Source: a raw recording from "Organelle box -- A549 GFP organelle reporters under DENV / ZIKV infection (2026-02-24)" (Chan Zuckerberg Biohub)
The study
Live human A549 lung adenocarcinoma cells, each well carrying one GFP-tagged organelle marker, were imaged in 3D every 6 hours on a spinning-disk confocal. There were four conditions: two uninfected replicate wells, Dengue virus and Zika virus. The archive also holds machine-predicted nucleus and membrane channels, which are not shown here.

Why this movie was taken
It is one field of uninfected control well B5, for comparison with infected wells carrying the same marker. Left panel: GFP-tagged RAB11A, a marker for recycling endosomes, as a maximum projection that may not span the cells' whole depth. Right panel: label-free phase of the same field, one plane, reconstructed from brightfield. There are only 4 frames, at 0, 6, 12 and 18 h after the first; filming began a few hours after virus was added to the infected wells. Scale 0.352 µm per pixel. GFP is reduced in size, shown with gamma 0.7 and fixed contrast, and can saturate. Bleaching, drift and focus are uncorrected. Cells can move, divide or detach unseen between frames. Fields of one well may overlap and are not independent replicates.

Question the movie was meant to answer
Without virus, how do the RAB11A signal and the cells' number, shape and arrangement compare across the four time points?

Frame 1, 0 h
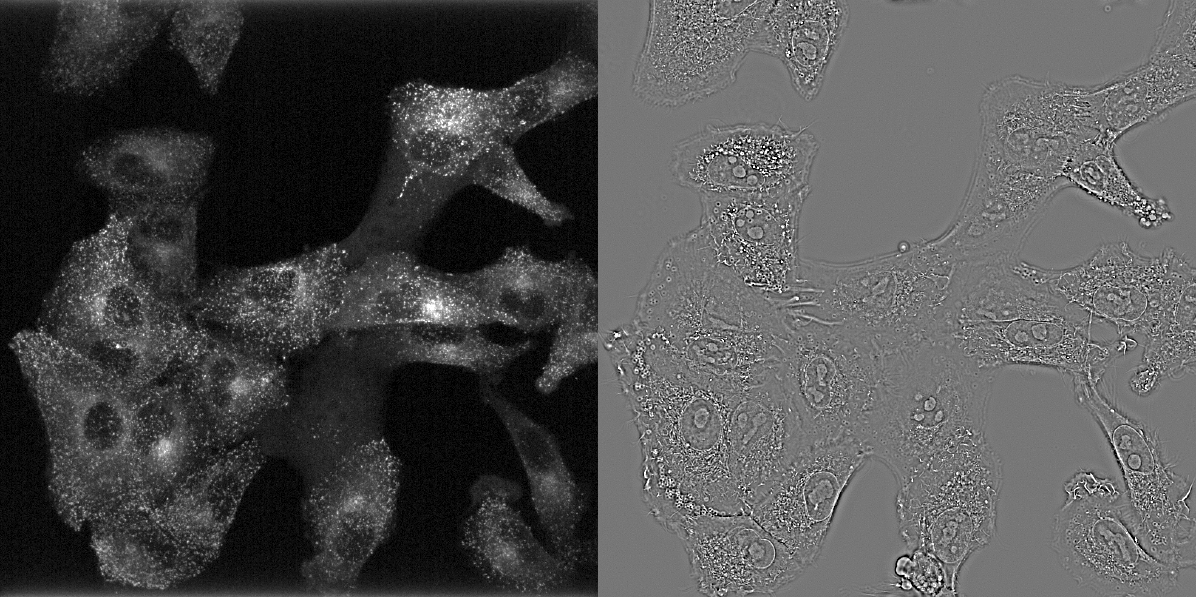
These A549 cells recycle much of the membrane and receptors they internalise, and RAB11A helps run the slow route back to the surface. In other cells, GTP-bound RAB11A sits on recycling endosomes and recruits effectors that link them to motors. Dynein gathers the endosomes near the centrosome, while kinesins and myosin V carry them outward. GDP-bound RAB11A can be held in the cytosol by GDI. This uninfected well shows how the pool and its cells vary without virus, the baseline for judging Dengue or Zika effects.

At the start, about two dozen flat, spread cells are present, most of them joined in an unfilled sheet whose free edges border open substrate, with roughly a third of the field still bare. Their nuclei, with distinct nucleoli, are in interphase; I see no clear mitosis. RAB11A marks scattered puncta reaching the cell margins, and several cells also concentrate it beside the nucleus, most strikingly in the central cell, probably at the pericentrosomal recycling compartment. Nuclei largely exclude it. Two broad bridging cells carry only faint, diffuse signal with few puncta, so expression probably differs between cells, although the projection could miss some depth. A blebbed cluster at the lower edge may be a dying cell, so some loss may occur without virus.

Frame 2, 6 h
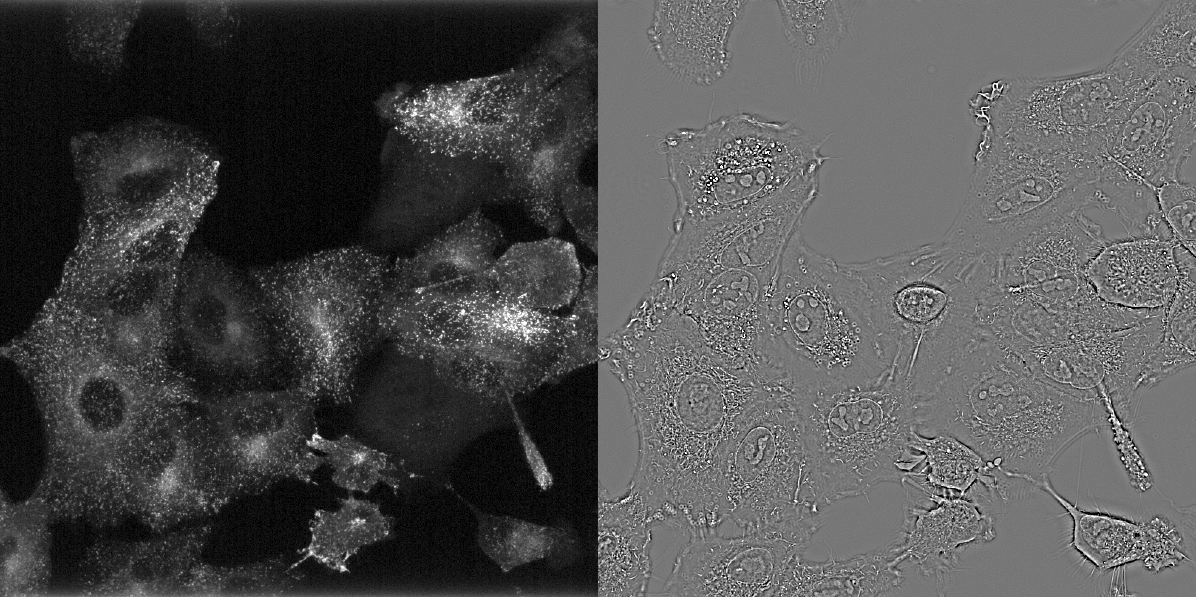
Over six hours these cells migrate and change neighbours, while RAB11A keeps its basic pattern of scattered puncta plus a juxtanuclear pool. The sheet stays unfilled, but cells pack more closely on the central right side. Long, thick processes there look like trailing tails, and one carries RAB11A. Several cells are now compact and angular with fine fibres at their edges, including an adjacent pair near the lower free edge with bright RAB11A at their margins. That pair may be daughters respreading after an unseen division, or cells that retracted; their thickness could brighten the projection. The blebbed cluster is gone, perhaps detached.

The brightest central cell, probably the same one as before, now holds a broader cloud of puncta instead of a tight focus, suggesting its recycling compartment has loosened or moved, perhaps with a shifting motor balance. Two broad cells, probably the earlier bridging cells, remain faint with few puncta, which favours stable low expression over a passing redistribution.

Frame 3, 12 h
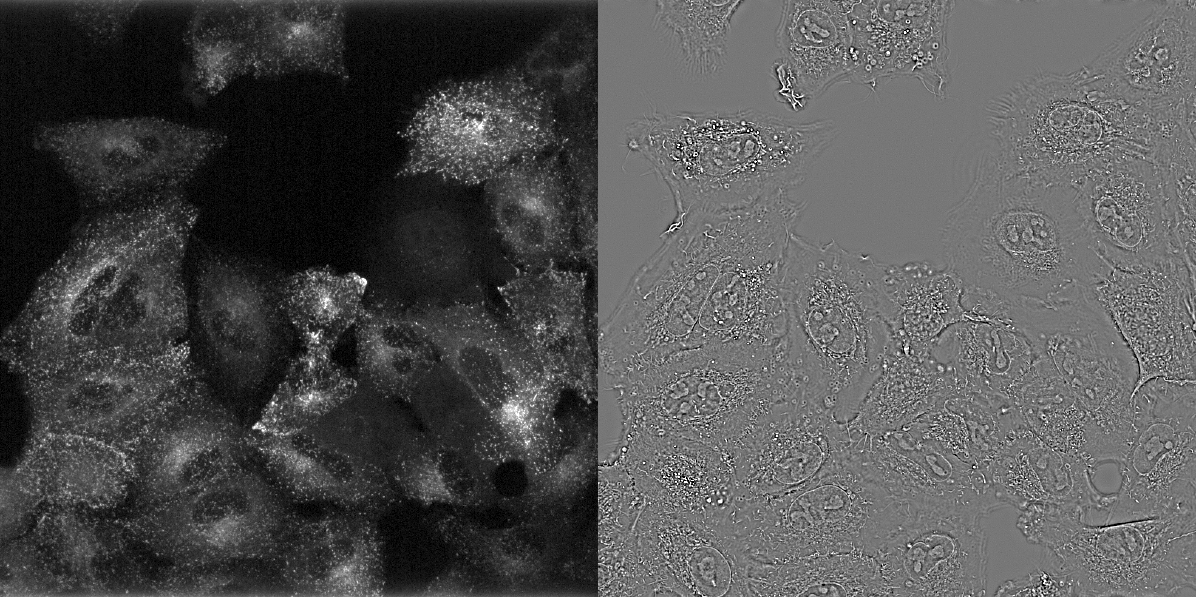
The uninfected cells keep migrating and probably proliferating, and between 6 and 12 h they cover much of the open substrate along the lower part of the sheet; bare surface falls from about 27% to 19% of the field. Flat interphase cells now lie where there was bare surface, leaving a small round opening, a larger gap below it and a notch at the sheet's outer edge, though some cells may have crawled in from outside the field. The RAB11A-bearing tail has gone, consistent with retraction as its owner moved.

Two small RAB11A-rich cells now meet at a narrow neck in the middle, each with its own central pool and bright outer corners. Puncta cluster at the neck beside a small refractile body that could be a midbody, so a recently divided pair is plausible. They may be daughters of the punctate cell that sat there at 6 h, or the earlier compact pair after migrating. In other cells, RAB11 endosomes enter the furrow and midbody during cytokinesis (PMC3310825), but no mitosis was caught here.

A strong juxtanuclear pool persists to their right, probably in the earlier brightest cell. The upper faint cell is still faint. Where one faint cell lay lower in the sheet, two faint territories now lie on either side of a dark cleft, each apparently with its own nucleus, as if the cell had divided and both daughters kept its low expression.

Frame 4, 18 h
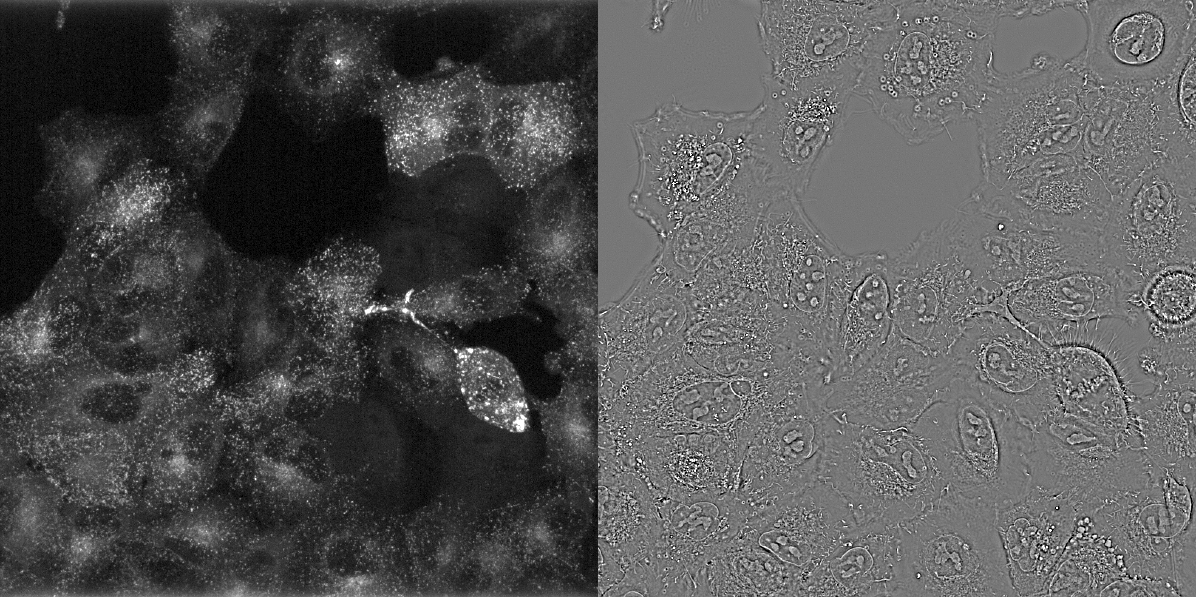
The uninfected cells keep filling the substrate, and one is now probably in mitosis, so division contributes alongside migration. About 40 nuclei share the field, up from about 30, and bare surface has fallen to roughly a tenth. Cells have joined above the main bare area to enclose it, and the small round opening has closed.

The probable mitotic cell has contracted into a compact body about 34 by 19 µm, bristling with retraction fibres and trailing a long, branched, RAB11A-rich tail. It shows no nucleus; instead a granular bar about 17 µm long crosses its middle, nearly at right angles to its long axis, and RAB11A is weaker along it. This looks like a metaphase plate, although no channel reports chromosomes. Cells entering mitosis dismantle focal adhesions, draw in their margins and leave such fibres (PMC9106588). It may be the cell that had the strong juxtanuclear pool; its RAB11A is now in coarse puncta throughout the body, clustered most at one end. In human cells, recycling endosomes carry centrosome proteins during metaphase (PMC8933627), so this may be mitotic repositioning, although thickness also raises the signal.

Where one strongly punctate cell sat at the upper right, two similar neighbours now lie side by side, one apparently binucleate. The faint cell below also appears replaced by two, and the lower faint pair remains. These fit daughters inheriting their mother's expression level. A rounded cell at the right margin may be mitotic or detaching.

The small pair's narrow neck is gone and spread punctate cells occupy its place, consistent with completed abscission or simple separation.

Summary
RAB11A works on recycling endosomes that return internalised membrane and receptors to the surface. In other cells, motors balance their gathering near the centrosome against their spread outward. Here both pools persist in uninfected A549 cells: scattered puncta, plus a juxtanuclear concentration in some cells.

At 0 h, about two dozen flat cells form a sheet with open edges, and one central cell has a tight perinuclear focus. By 6 h the cells have rearranged. The probable same cell holds a broader cloud, and compact cells and tails have appeared. By 12 h the cells cover most of the lower substrate, two small RAB11A-rich cells meet at a narrow neck, and the lower faint cell appears replaced by two. By 18 h about 40 nuclei share the field and cells enclose the main bare area. One contracted cell with retraction fibres and a branched tail has a bar across its middle in place of a nucleus, so it is probably in metaphase.

Migration and division probably both fill the sheet, though no division was followed through. Cells with little signal recur throughout.

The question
Partly answered. All four frames show scattered RAB11A puncta with variable juxtanuclear pools, so I see no field-wide reorganisation without virus. Individual cells differ greatly. The brightest local RAB11A is usually the juxtanuclear pool of spread cells; the compact pair at 6 h is dimmer overall, and the probable mitotic cell at 18 h is about as bright overall as its brightest spread neighbours, with coarser puncta. Visible nuclei rise from about 24 to about 40 (hand counts), while bare substrate falls from roughly a third to a tenth of the field; entry from outside could contribute. Most cells stay flat, but compact or rounded ones appear at 6, 12 and 18 h, and some probably reflect division. An infected field would need its rounded cells checked for mitosis before calling them a viral effect.

Six-hour gaps prevent reliable tracking, and brightness trends cannot be separated from bleaching, focus or saturation. One field cannot establish the normal range or any viral effect.

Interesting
1. Two faint cells at 0 and 6 h become three by 12 h and four by 18 h, each lying where a faint cell lay before, and the strongly punctate upper-right cell also appears doubled. Reporter level may be inherited, or silenced in some lineages. Confidence is high for stable differences and moderate for inheritance. Test by tracking lineages every 10 minutes and staining endogenous RAB11A.

2. Puncta cluster beside a refractile body at the narrow neck at 12 h, and the neck is gone at 18 h. In the probable metaphase cell at 18 h, coarse puncta are spread through the body and cluster at one end. RAB11 endosomes may be repositioned through division, reaching the furrow and midbody as in other cells (PMC3310825), or two cells may simply have touched. Confidence is moderate for metaphase and low for the bridge. Test by faster imaging with chromosome and tubulin markers, then RAB11A depletion.

3. The upper-left cell keeps dense perinuclear granules from 0 to 18 h, yet carries little punctate RAB11A, as does a granular neighbour at 0 h. If it is one cell throughout, the granules may be lipid droplets, lysosomes or lamellar bodies, which A549 cells form more readily in long-term culture (PMC5085087). Confidence is high that granules persist there and low on identity. Test with lipid-droplet, lysosome and ABCA3 markers.

